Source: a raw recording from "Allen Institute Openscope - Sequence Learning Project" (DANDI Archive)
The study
Head-fixed mice on a running wheel passively watch three 2 s natural movie clips (A, B, C) while a two-photon microscope images four visual cortical areas at two depths each. Random-order sessions come before and after training on the fixed sequence A-B-C. The study asks whether cortical neurons come to predict a learned sequence, and whether this is common to several areas.

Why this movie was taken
It is one recording of many, not chosen for what it shows; a random-order session with three earlier training sessions on record, 57 min in. Awake male mouse 695164, 144 days old (Cux2-CreERT2;Camk2a-tTA;Ai93), primary visual cortex, 247 µm deep. GCaMP6f in upper-layer excitatory neurons brightens when a cell fires. Left: fluorescence. Right: dF/F against each pixel's median in this clip, 0% black to +77% white; flickering speckle is noise. 142 frames, 0-59.32 s, about 0.42 s apart, each averaging 4 raw frames; motion-corrected; 1.2 µm pixels. Grey screen starts at 0.8, 12.8, 22.8, 26.8 and 56.8 s; A at 2.8, 10.8, 18.8, 24.8, 34.8 and 44.8 s; B or C otherwise. Running is mostly 40-70 cm/s until 33 s, under 20 until 48 s, then 21-56.

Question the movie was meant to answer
Which cells change brightness, when, and is there any relation to clip, grey screen or running?

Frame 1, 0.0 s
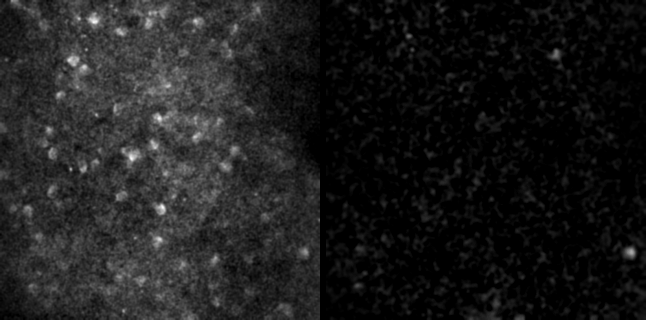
We are looking at excitatory pyramidal neurons in layer 2/3 of primary visual cortex, in an awake, running mouse. Each compact bright spot is probably a soma filled with GCaMP6f, and the haze between them is neuropil, the mesh of dendrites and axons. The dark indentation at one margin is probably the shadow of a blood vessel. When a neuron spikes, voltage-gated channels admit calcium, GCaMP6f binds it and brightens within roughly a hundred milliseconds, then fades over several hundred as calcium is cleared. Thalamic and local inputs give each cell its preferred visual features, and in other work on V1 locomotion often raises the gain of these responses. Firing in this layer is typically sparse. The recording asks whether particular cells follow movie clips, grey screen or running; the order is random, so any learned expectation can't be read simply from sequence position.

At this moment, 1.2 s into a grey screen and during the fast-running period, the population is mostly quiet. One soma near the margin opposite most of the labelled cells is about 40% above its own median, and a second, far from it, is weakly raised, so a blank screen does not silence every cell. Resting brightness is no guide: many bright somata show no dF/F rise, probably reflecting indicator level or baseline calcium. The close-up region holds only noise-level speckle. A single frame cannot tie either active cell to the grey screen or to running.

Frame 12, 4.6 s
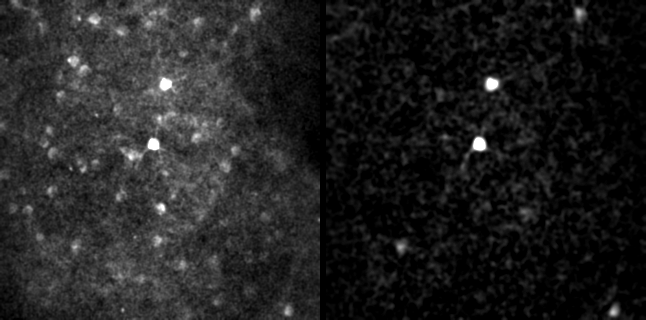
During clip A, V1 neurons fire strongly one after another, whereas the grey screen before it drew only faint, brief rises. The two cells raised during the earlier grey fade to baseline by 1.7 s. About 1 s into A, one soma brightens sharply, and by 4.2 s, 1.4 s in, a soma near the far upper corner has risen more modestly. By 4.6 s the first is back near baseline while two other cells, one of them its close neighbour, are strongly active, with weaker rises in three scattered cells near the margins. The upper of the strong pair was barely visible at rest, so low resting fluorescence did not mean an unresponsive cell.

This succession probably reflects different cells detecting different features as the scene changes: visual latency is only about a tenth of a second, so these are not simple onset responses. The thin processes lit beside the first soma and its neighbour are probably dendrites, with calcium entering as spikes travel back into them. Running was fast during grey as well, so speed alone is a poor explanation, but only repeats at matching times in A can establish clip tuning.

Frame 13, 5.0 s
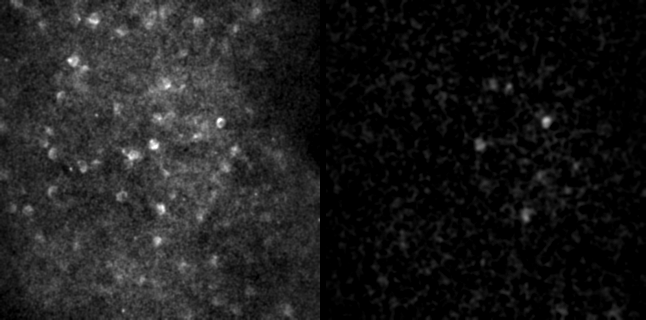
As clip A gives way at 4.8 s to the next clip (B or C), the late-A ensemble stops firing strongly and a different, weaker set appears. The upper of the two strongly active somata falls almost to its median within 0.42 s. Its neighbour keeps only a modest rise, and the process lit beneath it disappears. Such a fast fall fits spiking that had stopped or dropped sharply, with pumps and exchangers clearing calcium and GCaMP6f releasing it. The fainter cells toward the field margins fade too.

Meanwhile a soma nearer the vessel shadow, not raised at 4.6 s, brightens moderately, and its dim centre fits indicator excluded from the nucleus. Another cell below the former pair rises more weakly. These could be early responses to the new clip, since visual latency is short enough, but spikes from A's last moments could also contribute. The mouse was still in its fast-running period, so the turnover fits changing visual input better than locomotion, though one transition proves neither.

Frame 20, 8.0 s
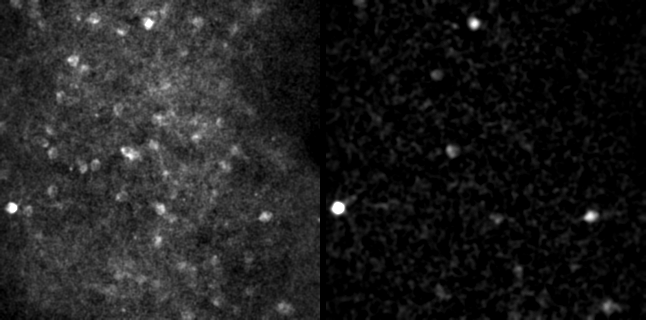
V1 neurons keep handing activity on within two successive showings of B, and one of them repeats its timing. The cell near the vessel shadow strengthens to a peak at 5.5 s and falls to baseline by 7.2 s, which supports a response to the new clip rather than leftover spikes from A. A soma near the upper margin follows, rising about 0.7 s into B and peaking at 5.9 s. Late in the clip, two cells far below are strongly active, and a thin curved process between them lights up, probably a dendrite carrying back-propagated spikes.

Shortly after the 6.8 s switch, the population is nearly quiet at 7.2 s. The upper-margin cell then brightens afresh at 7.6 s, 0.8 s into the second B, almost the same phase as before, as expected if a feature of B drives it. Other cells are less faithful: the vessel-shadow cell does not return, and one of the lower cells, active 1.9 s into the first B, is active again only 1.2 s into the second. At 8.0 s a far-margin soma jumps from near baseline without having fired in the first B. Two showings cannot exclude chance, but sustained fast running alone poorly explains this staggered firing.

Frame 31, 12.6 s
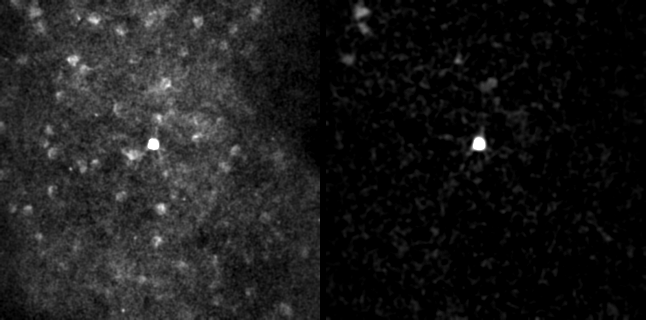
In this second A, V1 firing is again sparse and partly repeats the first showing at matching times. At 11.8-12.2 s, 1.0-1.4 s into A, the far upper-corner soma rises by more than 50%, as it did at that phase before. At 12.6 s, 1.8 s in, one central soma fires strongly, with faint adjoining processes that are probably dendrites; it is the lower of the two cells that were strong at this phase in the first A. Its upper partner manages only a weak rise. The soma that burst 1 s into the first A stays quiet. Repeats of this kind suggest features of A drive these cells with variable strength; in other V1 imaging, cells answer natural movies in sparse, well-timed but stochastic episodes (PMC8397750).

That missing soma had fired instead at 8.4 s, in B, together with the far-margin soma, whose dendrites lit up, so it is not specific to A. During the third B, the far-margin soma dims from 9.3 s, probably with some spiking continuing. The upper-margin cell strengthens again at 9.7 s, 0.9 s into this B, then is almost silent 0.42 s later, along with two newly active somata. A bottom-margin cell stays bright through the 10.8 s switch, then fades, so its activity just after onset is probably carry-over.

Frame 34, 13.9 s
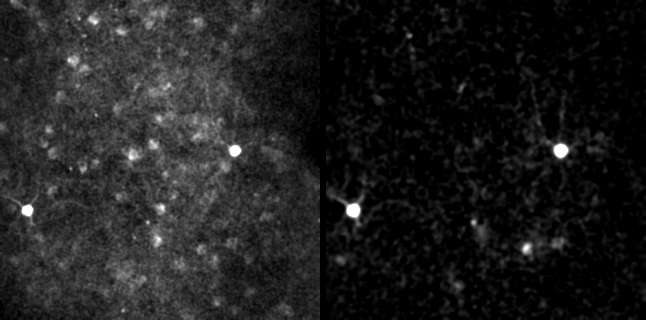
V1 neurons can fire strongly without a movie: about 1.1 s into the grey screen that began at 12.8 s, two somata about 260 µm apart jump from near baseline to intense fluorescence within one 0.42 s step. This goes well beyond the faint rises of the earlier grey screen. Thin processes light up around both cells, most clearly at the far-margin soma, and are probably dendrites taking in calcium as spikes travel back into them. This far-margin cell lies about 18 µm inward of the one that fired during B and is a different neuron.

The central cell from late A has dropped sharply by 13.0 s and is near baseline by 13.5 s, so its firing probably ended around clip offset. A lower cell instead climbs from 13.0 to 13.9 s.

The two big bursts come too late for a simple response to clip offset, and neither is probably leftover calcium. Spontaneous or internally driven firing seems likelier. Fast running may have raised excitability, but it was ongoing and cannot by itself explain the timing; one grey period cannot establish grey tuning.

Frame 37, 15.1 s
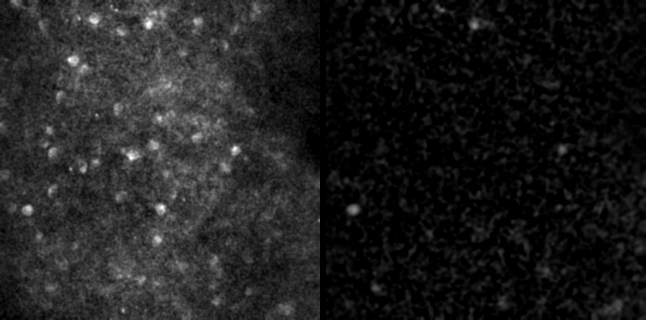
The two V1 neurons that burst during grey are winding down, and they start doing so before the next clip. Their dendrites lose signal first: by 14.3 s the vessel-side cell's processes are gone and the far-margin cell's are faint, while both somata still saturate the dF/F display. Thin dendrites have more membrane per volume and so probably clear calcium faster, though their weaker signal also sinks into noise sooner. By 14.7 s the bright somata have shrunk, and by 15.1 s the vessel-side one is almost at baseline and the far-margin one only weakly raised. This fits one brief burst each followed by calcium clearance, rather than sustained grey-driven firing or shut-off by the B or C clip starting at 14.8 s.

The lower cell fades too, while a neighbour just below it rises at 14.3–14.7 s, then falls. Shortly after clip onset the population is nearly quiet; only an upper-margin soma, perhaps the one active in earlier B or C clips, rises modestly. That could be an early visual response, but needs repeats.

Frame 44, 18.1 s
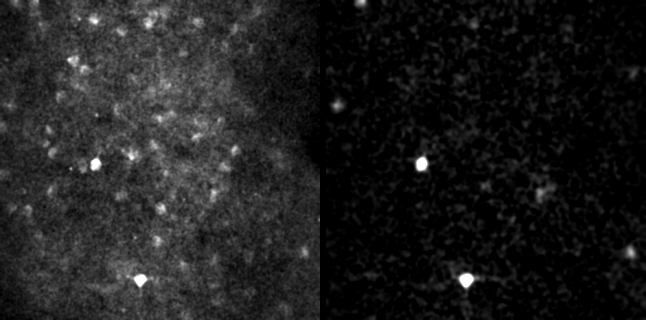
One pyramidal neuron at mid-field fires in three bursts across two successive showings of C. It leaps from baseline between 15.6 and 16.0 s, falls by about half at 16.4 s, is intense again at the 16.8 s switch, and fades to a moderate level by 17.7 s as calcium clears. By 18.1 s it is intense once more. Each rebound requires fresh spikes. The first and last bursts come 1.2 and 1.3 s into the same clip, the best hint so far that a feature of C drives this cell, though two showings cannot exclude chance. The middle burst falls where one C gives way to the next, so its trigger is open.

A cell near the lower margin rises weakly at 17.2 s, then saturates the dF/F display by 17.7 s, with short processes around its soma, probably proximal dendrites. It was silent in the previous C, so not every response repeats. A top-margin cell is active in both clips, and other cells join at 18.1 s, one of them near the lower vessel-side margin.

The far-margin soma fades slowly until about 16.0 s, so my "one brief burst" was too firm: a few trailing spikes are likely.

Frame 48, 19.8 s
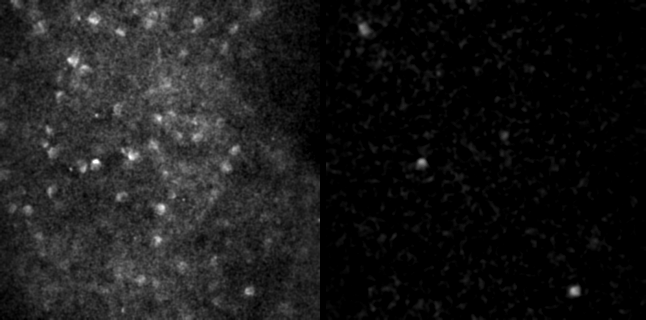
The C ensemble breaks up around the return of clip A at 18.8 s, and little of A's opening draws strong new firing. By 18.5 s the top-margin cell is silent and the lower-margin cell is already dimming, reaching near baseline by 18.9 s, while a central soma makes a brief rise confined to 18.5 s.

The mid-field neuron drops at 18.5 s, is intense again at 18.9 s, then fades through 19.8 s. That rebound needs fresh spikes, and it completes a pattern: both showings of C carried one burst about 1.2 s in and another as the clip ended, at 16.8 and 18.9 s. Each frame pools 0.42 s, so C's last features and the switch itself cannot be separated. The following clip was C once and A once, which favours the end of C over a response to the next clip.

A cell toward the lower vessel-side margin begins rising at 18.5 s, before A, and stays strong until 19.4 s, so A cannot have started its response, though it may have prolonged it. At 19.8 s, 1 s into A, the far upper-corner soma rises by about 33%, for the third A in a row at this phase. The sharp burst of the first A does not recur. Running was still fast.

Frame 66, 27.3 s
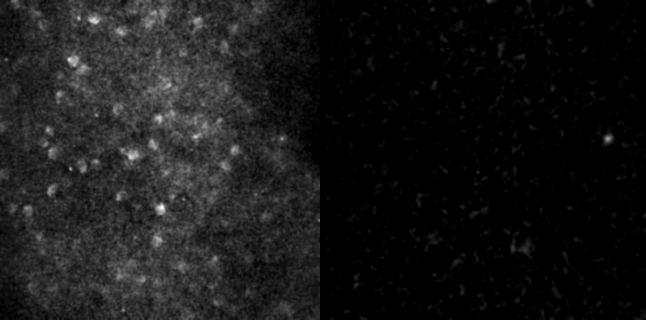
V1 neurons keep firing sparsely across clips and grey, and several now repeat at fixed phases. The soma near the far upper corner is raised again 1.3 s into the 24.8 s A, so it has risen 1.0-1.5 s into all four showings of A and stayed near baseline in grey: the clearest clip response so far. Late in the 18.8 s A, at 20.6 s, weak rises return in three of the cells raised at that phase in the first A. The mid-field neuron fires at 22.7-23.1 s, again as C ends, but without its earlier burst at 1.2 s. A lower soma also bursts 0.7 s into that C.

The 22.8 s grey brings strong firing in a vessel-side soma near the upper margin. It is still weakly raised at A's onset, probably from late grey spikes. In A, a lower-margin soma fires with a thin process, probably a dendrite, and an upper vessel-side soma rises at 26.5 s, 1.7 s in.

At 27.3 s a cell by the vessel shadow is active 0.5 s into grey. It was weakly raised in all three earlier grey periods seen and quiet during clips, so it may prefer the blank screen rather than fire spontaneously. All of this occurred during fast running.

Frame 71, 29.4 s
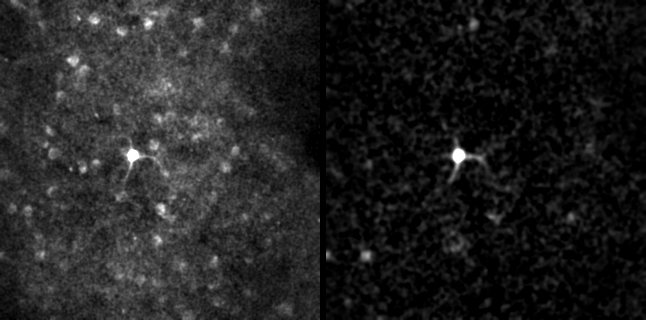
One mid-field pyramidal neuron fires an intense burst about 0.6 s into the B clip that began at 28.8 s. Its soma goes from baseline at 29.0 s to saturating dF/F at 29.4 s, and several branching processes light up with it. These are probably basal dendrites, with spikes travelling back into them and opening calcium channels. Visual latency is much shorter than 0.6 s, so a feature within the clip is a likelier trigger than its onset. The cell did not do this in the three earlier B clips, however, so any such drive is unreliable and spontaneous firing remains possible. Two other somata rise modestly.

The preceding grey period had its own succession. The vessel-shadow cell peaks at 27.8 s, 62% above its median, and drops by 28.6 s, before the clip, so the clip did not end its firing. A lower cell strengthens through 28.6 s, then fades; the same cell climbed during the 12.8 s grey and was quiet in the clips between. Both are candidates for cells that prefer the blank screen.

The diffuse background, low during grey, also rises slightly from about 28.2 s, before the clip; neuropil activity or slight axial movement could explain this. Running was still fast, so speed alone does not account for the burst's timing.

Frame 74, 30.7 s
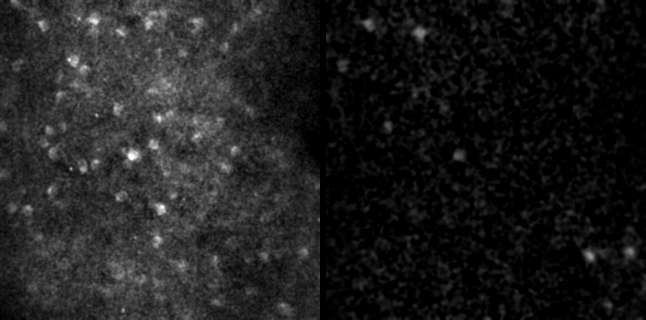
The mid-field neuron's firing was a short burst within the B clip, and its calcium is now largely cleared. Its dendrites are almost dark by 29.9 s while its soma still saturates dF/F, then the soma falls to a weak rise at 30.3 s and is only slightly raised at 30.7 s. This order repeats the dendrite-first clearance seen after the grey bursts, and the drop precedes the 30.8 s switch, so clip offset did not end the firing.

Other V1 neurons take over in turn. An upper-margin cell and another below it are moderately active at 29.9 s, and a corner soma far from the vessel jumps from baseline to saturation at 30.3 s, with faint adjoining processes, then drops to a modest rise within 0.42 s, suggesting only a few closely spaced spikes. By 30.7 s, two lower vessel-side cells are weakly active.

The upper-margin cell was also active about 1 s into each of the three earlier showings of B, so a feature of B probably drives it. The mid-field and corner cells did not fire in those showings, so for them an unreliable visual drive and spontaneous firing are both possible. Fast running continues throughout.

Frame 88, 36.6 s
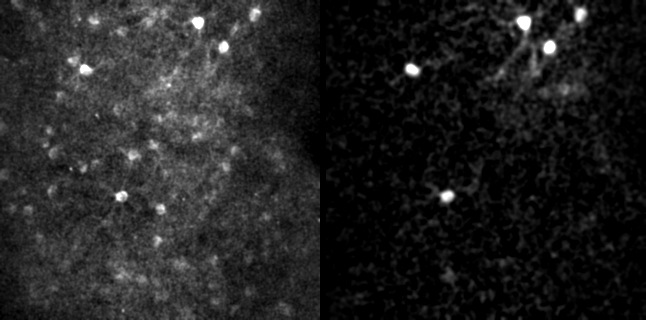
V1 neurons pass from sparse, staggered firing through near silence into the strongest joint activation in these notes. At 35.8 s, 1 s into clip A, little is raised beyond a weak rise in the far upper-corner soma, at its usual phase; by 36.6 s five scattered somata are intensely bright. Branches run from the two near the vessel-side upper margin, probably dendrites carrying back-propagated spikes, and a diffuse patch below them suggests local neuropil activity. The selective rise of a few cells argues against tissue movement.

Two of the five have fired at this phase before. The one nearest the vessel-side upper corner was raised late in the first A and weakly in the third and fourth; the soma below it was raised late in the third and fourth. A late feature of A therefore probably drives them, perhaps reinforced by the recurrent links known between similarly tuned V1 neurons. The other three are new, and the central pair of the first A stays silent.

Beforehand, the mid-field C neuron fires at 32.0 s, 1.2 s into C, and again at the clip's end at 32.8 s, its third showing with both bursts, joined by a second mid-field soma. The upper-margin B cell answers 0.9 s into B at 33.7 s, then strengthens into A before falling quiet by 35.8 s. Running had slowed below 20 cm/s by 36.6 s, so strong firing does not need fast running.

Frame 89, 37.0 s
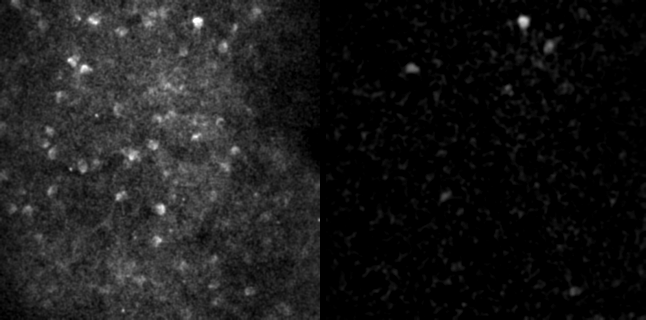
The joint burst was brief: all five V1 neurons are quieting together 0.2 s after clip A gives way to a B or C clip. The soma at the upper margin stays clearly raised, three others keep only a weak rise, and the one nearest the upper vessel-side corner is back at its median. The branches have gone dark, the dendrite-first clearance seen before, and the diffuse patch has nearly faded too, as expected if it was local neuropil activity.

The falls may have begun before the switch. Visual latency leaves only about 0.1 s for clip offset to act, probably too little for GCaMP6f to drop this far, so a feature late in A, or a shared spontaneous event, probably stopped driving the cells. The upper-margin cell may have fired longer or simply had a higher peak, hidden by display saturation.

The new clip has drawn no strong response yet; only a soma near the lower vessel-side margin and one in the upper mid-field rise weakly.

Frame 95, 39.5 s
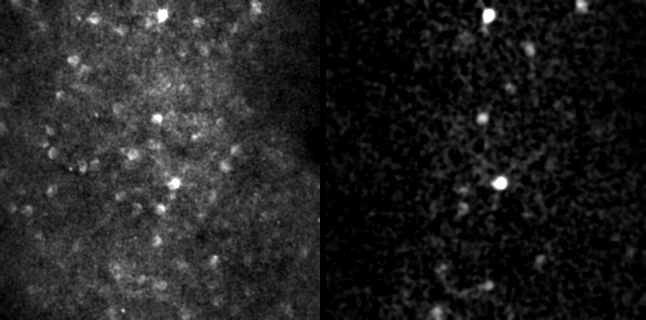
V1 neurons go back to taking turns after the joint burst, then two fire strongly together about 0.7 s into the next clip, C. In the B that began at 36.8 s, several cells rise modestly at 37.4 s, among them the neuron that burst 0.6 s into the 28.8 s B, now at the same phase but without lit dendrites. A lower vessel-side soma follows at 37.9 s, 1.1 s in; it was also active 1.2 s into the second B. A cell below it then leaps from baseline to intense by 38.3 s, with thin processes that are probably dendrites. These fade by 38.7 s while its soma stays bright, the dendrite-first clearance again. The soma is weak by 39.1 s, so its burst probably ended near the 38.8 s switch, though offset need not have caused this.

At 39.5 s a central soma and one near the upper margin, both near baseline 0.42 s earlier, saturate dF/F, and a third between them rises moderately. The delay suits a feature within the clip better than its onset, but neither strong cell fired at this phase in the four earlier C clips, so a shared spontaneous event remains possible. Running is still slow, which strengthens the case that intense firing does not require fast locomotion.

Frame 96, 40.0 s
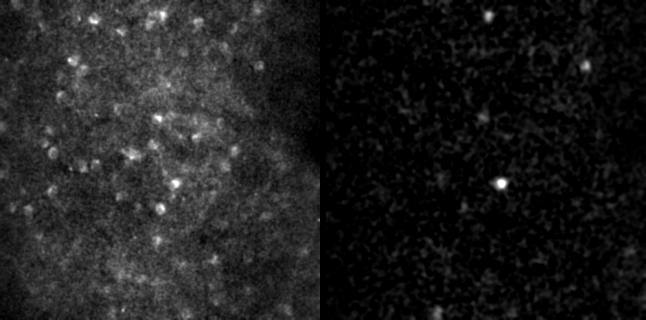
The two neurons that fired together are now separating, still inside the same B or C clip, so no clip change can explain their falls. The upper-margin soma drops from saturation to a moderate rise within 0.42 s, so its spiking had probably stopped or nearly so. The central soma still saturates dF/F at its core, though its bright area has shrunk. It may have fired longer or simply reached a higher peak, which saturation hides. The moderately active cell between them is almost back to its median, as are two cells near the upper vessel-side margin, while a bottom-margin soma stays raised.

One new soma beside the vessel, at baseline at 39.5 s, is moderately active 1.2 s into the clip, and it also stands out in raw fluorescence. The change of active cells without a clip switch fits features changing within the movie, though spontaneous firing could look the same. Running is still slow, so this turnover does not require fast locomotion.

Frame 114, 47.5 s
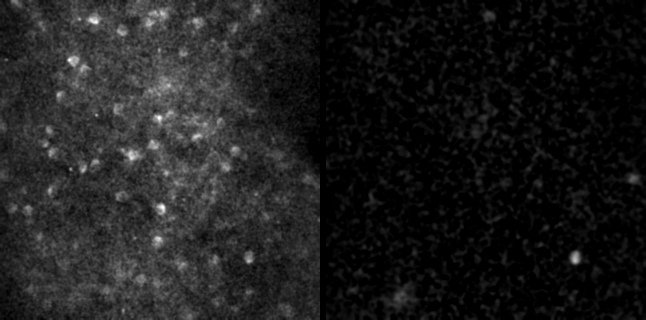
One lower vessel-side pyramidal neuron fires repeated bursts across B, C, A and C, unlike the brief turns of most cells. It rises at 42.5-42.9 s around the switch from B to C, falls back, climbs again from 44.6 s, before A, and saturates dF/F at 45.0 s. By 46.3 s it has faded to about a third of that peak, then saturates afresh at 46.7 s, 1.9 s into A, and is fading at 47.5 s. These rebounds require fresh spikes, so this is serial bursting rather than steady firing. A may have boosted it but cannot be its only driver.

The vessel-side soma above peaks at 40.8 s, as C gives way to B, is quiet at 42.5 and 43.8 s, and fires again at 45.0 and 46.7 s, in the same frames as the lower cell. Shared input or chance could explain that. A star-shaped patch with radiating processes near the far margin at 42.5 s is probably a cell body with its dendrites.

The far upper-corner soma rises modestly again at 46.3 s, 1.5 s into A, so it has marked all six showings, though more weakly in the two at slow running. At 46.7 s the late-A group stays silent. The mid-field C neuron also stayed near baseline through the end of both slow-running C clips. Lower gain at slow running could explain this, but strong bursts in other cells show it is not required for firing.

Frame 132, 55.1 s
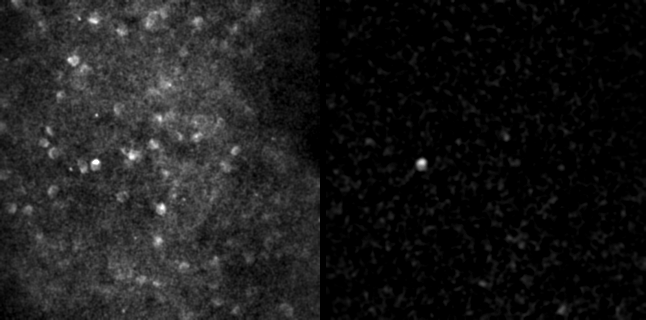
V1 neurons return to sparse turn-taking as the mouse speeds up again after 48 s, with no sustained rise across the population. The lower vessel-side cell's long series of bursts is over by 48.8 s. At that clip switch, the mid-field C neuron and its central partner fire strongly, along with somata at the vessel-side margin. The pair fired together at 32.8 s too, also as C ended, though B followed then and C follows now. The shared factor is the end of C rather than the next clip, even though a 0.42 s frame at the switch cannot separate C's last features from its offset. The C neuron had skipped the two C clips of slow running, so renewed running may have helped restore its response.

At 50.9 s the vessel-shadow cell that answered the first B fires at the start of B again, having stayed weak or silent in the B clips between, and the central partner fires as another C ends. A vessel-side cell near the upper margin had taken a turn at 50.1 s. By 52.6 s an upper far-margin soma and a central one are intense.

At 54.7-55.1 s the mid-field C neuron is bright again as C ends, with a faint process that is probably a dendrite and only a weak rise in its partner. It was near baseline from 50.1 to 52.6 s, so it fired anew. Strong firing in only a few cells argues against a uniform gain increase.

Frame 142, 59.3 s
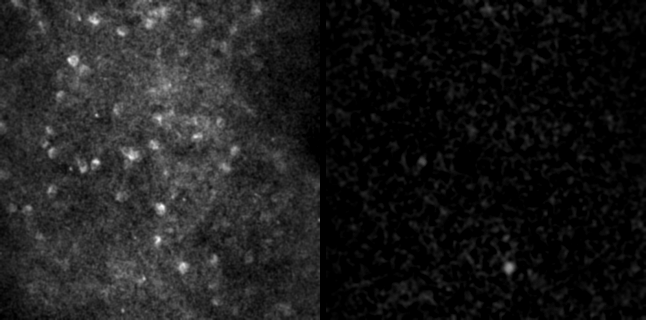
The mid-field C neuron gives its full pattern once more and then goes on firing in grey. Its soma is strong at 56.0 s, 1.2 s into C, drops to a weak rise at 56.4 s, and is intense again at 56.8 s as C ends, the same pair of bursts seen in three earlier showings of C. That repetition makes drive by features of C the best explanation. It stays saturated at 57.2 s, dims by 58.1 s and brightens again at 58.5 s, 1.7 s into grey. This last rebound requires fresh spikes without a movie, so C is not its only driver; spontaneous or internally driven firing seems likelier there.

The central partner fires with it at 56.8 s, as at 32.8 and 48.8 s, and a lower vessel-side soma and a far-margin cell are raised at the same moment. All three begin at or before the change to grey, not in response to the later grey screen, and are quiet by 58.1 s. At 59.3 s, about 0.5 s into C, the mid-field neuron is nearly silent and a lower central soma rises moderately; it also fired 0.7 s into the 20.8 s C, and weakly at this phase in another. Running continues throughout, so it cannot alone explain this selectivity.

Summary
Layer 2/3 pyramidal neurons of V1 combine thalamic and local cortical input. When one spikes, calcium enters and GCaMP6f brightens, then fades as calcium is cleared. Over this minute a few cells at a time fired, usually in short bouts, while most of the population stayed near its median. Under this sparse turn-taking, several cells repeated at fixed moments of a clip. A far upper-corner soma rose 1.0-1.5 s into all six showings of A. An upper-margin soma fired about 1 s into the first five showings of B. A mid-field neuron burst at the end of seven of nine completed showings of C, four times with an earlier burst at 1.2 s. Other strong firing did not repeat: two distant neurons in grey at 13.9 s, with lit dendrites, a neuron with branching dendrites at 29.4 s, intense in only one of eight B showings, and two cells at 39.5 s. Five cells lit together late in A at 36.6 s, two of them active at that phase before. One lower cell burst repeatedly across clips at 42.5-47.5 s.

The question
Mostly yes. Clip relation is clear for some cells. Across the active somata, repeats of one clip resembled each other more than different clips did, a difference that thousands of shuffles of the clip labels never matched. A also has a late group (4.6, 12.6, 36.6 s) whose members vary between showings. Responses are unreliable, as in other V1 imaging, where natural movies evoke sparse, well-timed but stochastic episodes (PMC8397750). Grey neither silenced nor generally drove the population, but a cell by the vessel shadow rose in all five grey periods that began within the clip, most strongly at 27.8 s, and hardly at all during movies. Running showed no clear relation to how many cells were active. The A, B and C cells above were weaker or silent in the slow-running showings, consistent with the higher V1 activity during running reported elsewhere (PMC8967903), but only a few showings were slow and time is confounded with speed. Sequence prediction cannot be judged.

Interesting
1. The mid-field C neuron and a central partner fired together as C ended (32.8, 48.8, 56.8 s), before B, C and grey in turn. The end of C is the shared factor; whether its last frames or its offset drives them is open. The coincidence is certain, the trigger a guess. Test: shorten C, or freeze its last frames, and see whether the burst moves.

2. Two distant neurons fired almost simultaneously about 1.1 s into grey (13.9 s), and not together in other grey periods. They could share internally generated input, or this could be chance. The firing is certain; the coupling is a guess. Test: compare their coincidences over many grey periods with time-shuffled data, alongside pupil and running.

3. Dendrites darkened before their somata (14.3, 29.9, 38.7 s). Thin processes probably clear calcium faster, given more membrane per volume, but weaker signal and somatic saturation could mimic this. The order is fairly sure, the cause is not. Test: fast unsaturated imaging of normalised decay, with evoked spike trains.

